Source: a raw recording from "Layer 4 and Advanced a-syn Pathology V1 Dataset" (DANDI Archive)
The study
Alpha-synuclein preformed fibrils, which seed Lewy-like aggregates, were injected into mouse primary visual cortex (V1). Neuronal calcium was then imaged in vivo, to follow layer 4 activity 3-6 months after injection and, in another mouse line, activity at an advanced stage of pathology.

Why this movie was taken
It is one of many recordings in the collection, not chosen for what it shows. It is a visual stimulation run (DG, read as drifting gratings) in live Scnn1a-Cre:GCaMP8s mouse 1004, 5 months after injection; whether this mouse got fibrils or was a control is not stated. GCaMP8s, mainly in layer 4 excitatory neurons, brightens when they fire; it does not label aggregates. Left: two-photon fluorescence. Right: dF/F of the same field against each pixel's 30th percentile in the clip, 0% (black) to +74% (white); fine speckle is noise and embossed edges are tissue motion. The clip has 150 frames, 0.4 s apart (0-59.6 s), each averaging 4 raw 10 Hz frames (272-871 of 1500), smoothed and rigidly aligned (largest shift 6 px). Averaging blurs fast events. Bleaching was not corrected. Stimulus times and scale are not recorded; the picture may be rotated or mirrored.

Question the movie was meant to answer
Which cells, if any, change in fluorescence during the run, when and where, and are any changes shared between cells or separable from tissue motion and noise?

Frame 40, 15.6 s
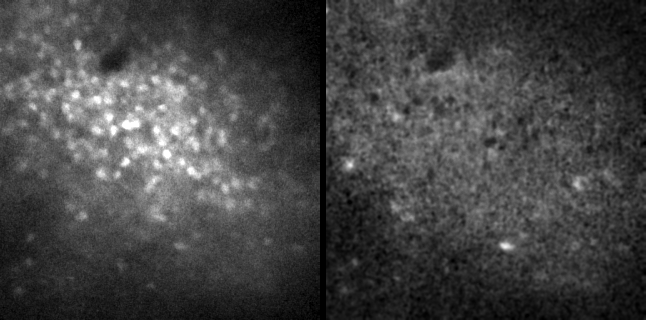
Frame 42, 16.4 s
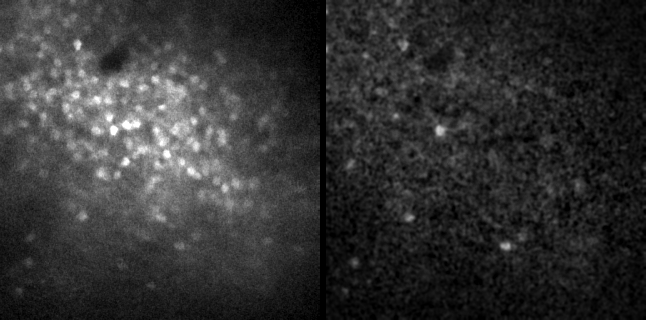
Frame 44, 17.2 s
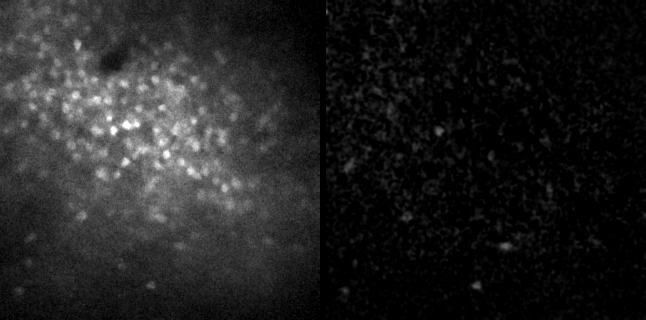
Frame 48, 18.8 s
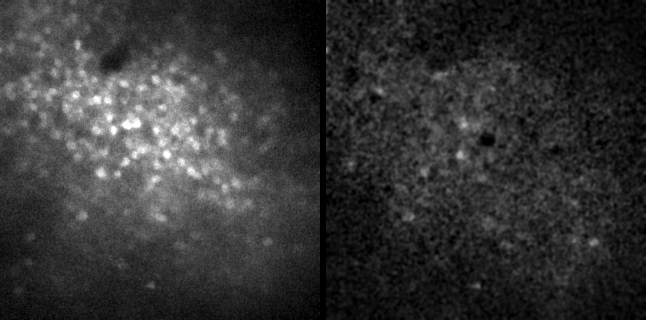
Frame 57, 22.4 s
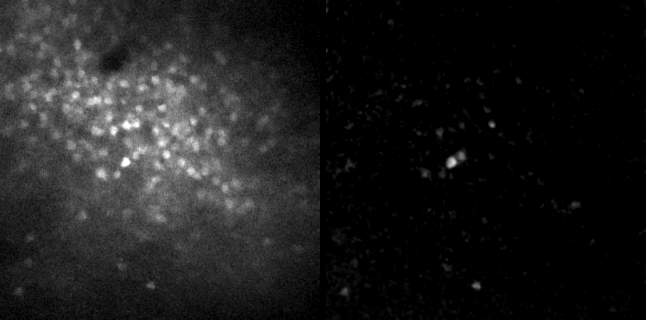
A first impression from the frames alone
The soma that is sharply dark at 18.8 s seems to be the one that surges at 33 s. Seen: the single strongly dark soma at 18.8 s occupies the same place relative to its neighbours as the soma that surges at 32.8-33.2 s and remains visible through 35.6, 38.8 and 40.8 s. The same place already looks dim at 15.6 s and dark at 22.0 s. Earlier notes treated these as two cells. Inference: a neuron with ongoing firing may first have been silenced, by inhibition or lost drive, and later strongly engaged. GCaMP can report a fall only from raised calcium, so a real dip would imply ongoing firing beforehand. The surge starts during tissue movement, so a different cell at a new depth is the main alternative.

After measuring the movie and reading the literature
Small dip, later flash: same cell not proven
A nerve cell that looks switched off in fact dims by only about a tenth for about a second, and a bright flash 14 seconds later is centred on the same spot but comes as the tissue moves, so one film cannot show that both came from the same cell.

The first reader proposed that a neuron silenced near 18.8 s is the one that surges at 33 s. The missing tests come first: without stimulus times, a depth reference and unclipped 10 Hz frames, neither silencing nor same-cell identity can be established. The observation is 1 dip and 1 surge in 1 cell.

The shared position holds. The dark spot lies within about 3 pixels of the soma centre, and the peak of the surge within about 1 pixel.

The dip is much smaller than it looks. Over three frames the soma falls 7-10%, depending on how background is removed. It is the lowest of 103 cells at that moment. The black spot arises because the surroundings brighten and the soma does not. The dip is marginal against the cell's own noise (shuffle p=0.042; phase-randomised p=0.059; p=0.004 when its own frames are left out of the noise). At some time, 16 of 103 cells dip as deeply. The supposed earlier and later dips at 15.6 and 22.0 s are not supported (-1.9% and +3.7%). Clipping could make the true dip somewhat larger than measured.

The surge is local and strong, but both panels clip at its peak. I first read it as starting beside the soma. A check went against that: rebuilt as absolute change, the soma centre rises as much as its left side at 32.0-32.4 s. The remaining offset of about 3.5 pixels is near the 90th percentile for other somas in still frames (108 onsets) and inside the range for moving frames (28 onsets). The surge is then centred on the soma while most neighbours dim. This favours the same soma.

Other measurements keep a second source open. The left side and the core varied almost independently earlier (17 of 84 comparison somas were as low; 3 of 84 without the dip). From 32.4 s the tissue moves, many cells change together, and image similarity falls and recovers slowly, as expected for a change of depth. I give about even odds that this soma itself fired.

In the other five movies a dip screen performed no better than shuffled data, except in one movie with heavy motion, so nothing is shown to repeat.

False transients from neighbours and brightness changes from axial motion are in print (PMC8815790; PMC7318612). No paper from this dataset was found. The cause of the dip, any inhibition, and any link between dip and surge are untested. Nothing bears on alpha-synuclein, because this mouse's injection is unknown.

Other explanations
Same neuron first suppressed, then strongly engaged (about 20%). For: same place within about 1 px; dip lowest of 103 cells at that time; the dip estimate may be too small because clipping flattens the background fit. Against: one dip and one surge; dip marginal (p=0.042 and 0.059) and matched by 16 of 103 cells; surge coincides with movement; no stimulus times.

Pure axial motion for both (about 5%). For: the target falls 20% in the 2.4-2.8 s motion event. Against: the 18.8 s population pattern hardly matches that event (r=0.20) or the later plane change (-0.07), and the surge is too local.

Pure noise or display for the dip (about 20%, as to the dip alone). For: shuffle results above, bright-background epoch, control soma's ratio also falls to 0.95. Against: three consecutive low frames, the only such run at or below -5.5% in the window; p=0.004 against noise excluding it.

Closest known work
Nearest: PMC8815790 (opened, passages). Its Figure 1 shows false transients in a neuron's trace from a dendrite, background or neighbour whose spatial profile does not match the soma. Same: the question of which source lit up. Differs: here the peak does match the soma, and the plane shifts.

PMC7318612 (opened, passages): axial movement in awake mouse V1 changes ROI brightness; it says somata change relatively little over a few microns. Same: the confound. Differs: synaptic boutons with a reference volume.

PMC5519560 (opened, passages): grating-driven neuropil contaminates somata, mostly along z. Differs: layer 2/3.

PMC8643497 (opened, passages): hyperactive layer 2/3 somatosensory cortex in fibril mice; no matching event in the passages read. PMC6971207 (opened, passages): layer 4 responses decline over days.

Left as new: nothing general; one unresolved example.

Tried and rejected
Withdrawn after rechecking: that the core was unchanged at 32.0-32.4 s and the surge began beside the soma. 57% of core pixels are clipped in the left panel then; the unclipped reconstruction shows the core rising too. Holes in the 32.8-33.6 s difference images are also clipping.

Withdrawn: that the raised baseline explains the darkness (it is only about 2%), and that dips recur in other movies (not above shuffle in 5 of 6 movies).

A fixed 4 s rhythm was not established (weak spectral peaks at 6.2, 5.6 and 4.0 s, 8-10% of power each).

Raw-data processing: averaging four 10 Hz frames hides true duration and blurs moving frames; resizing 512 to 320 px and smoothing can merge neighbours; rigid alignment cannot correct depth; the clip is 600 of 1500 raw frames, so recurrence cannot be judged. These could produce a false single-cell surge, less easily a three-frame dip confined to one soma. The reconstruction in a check assumes the right panel was computed from unclipped data, and its baseline comes from the partly clipped left panel.

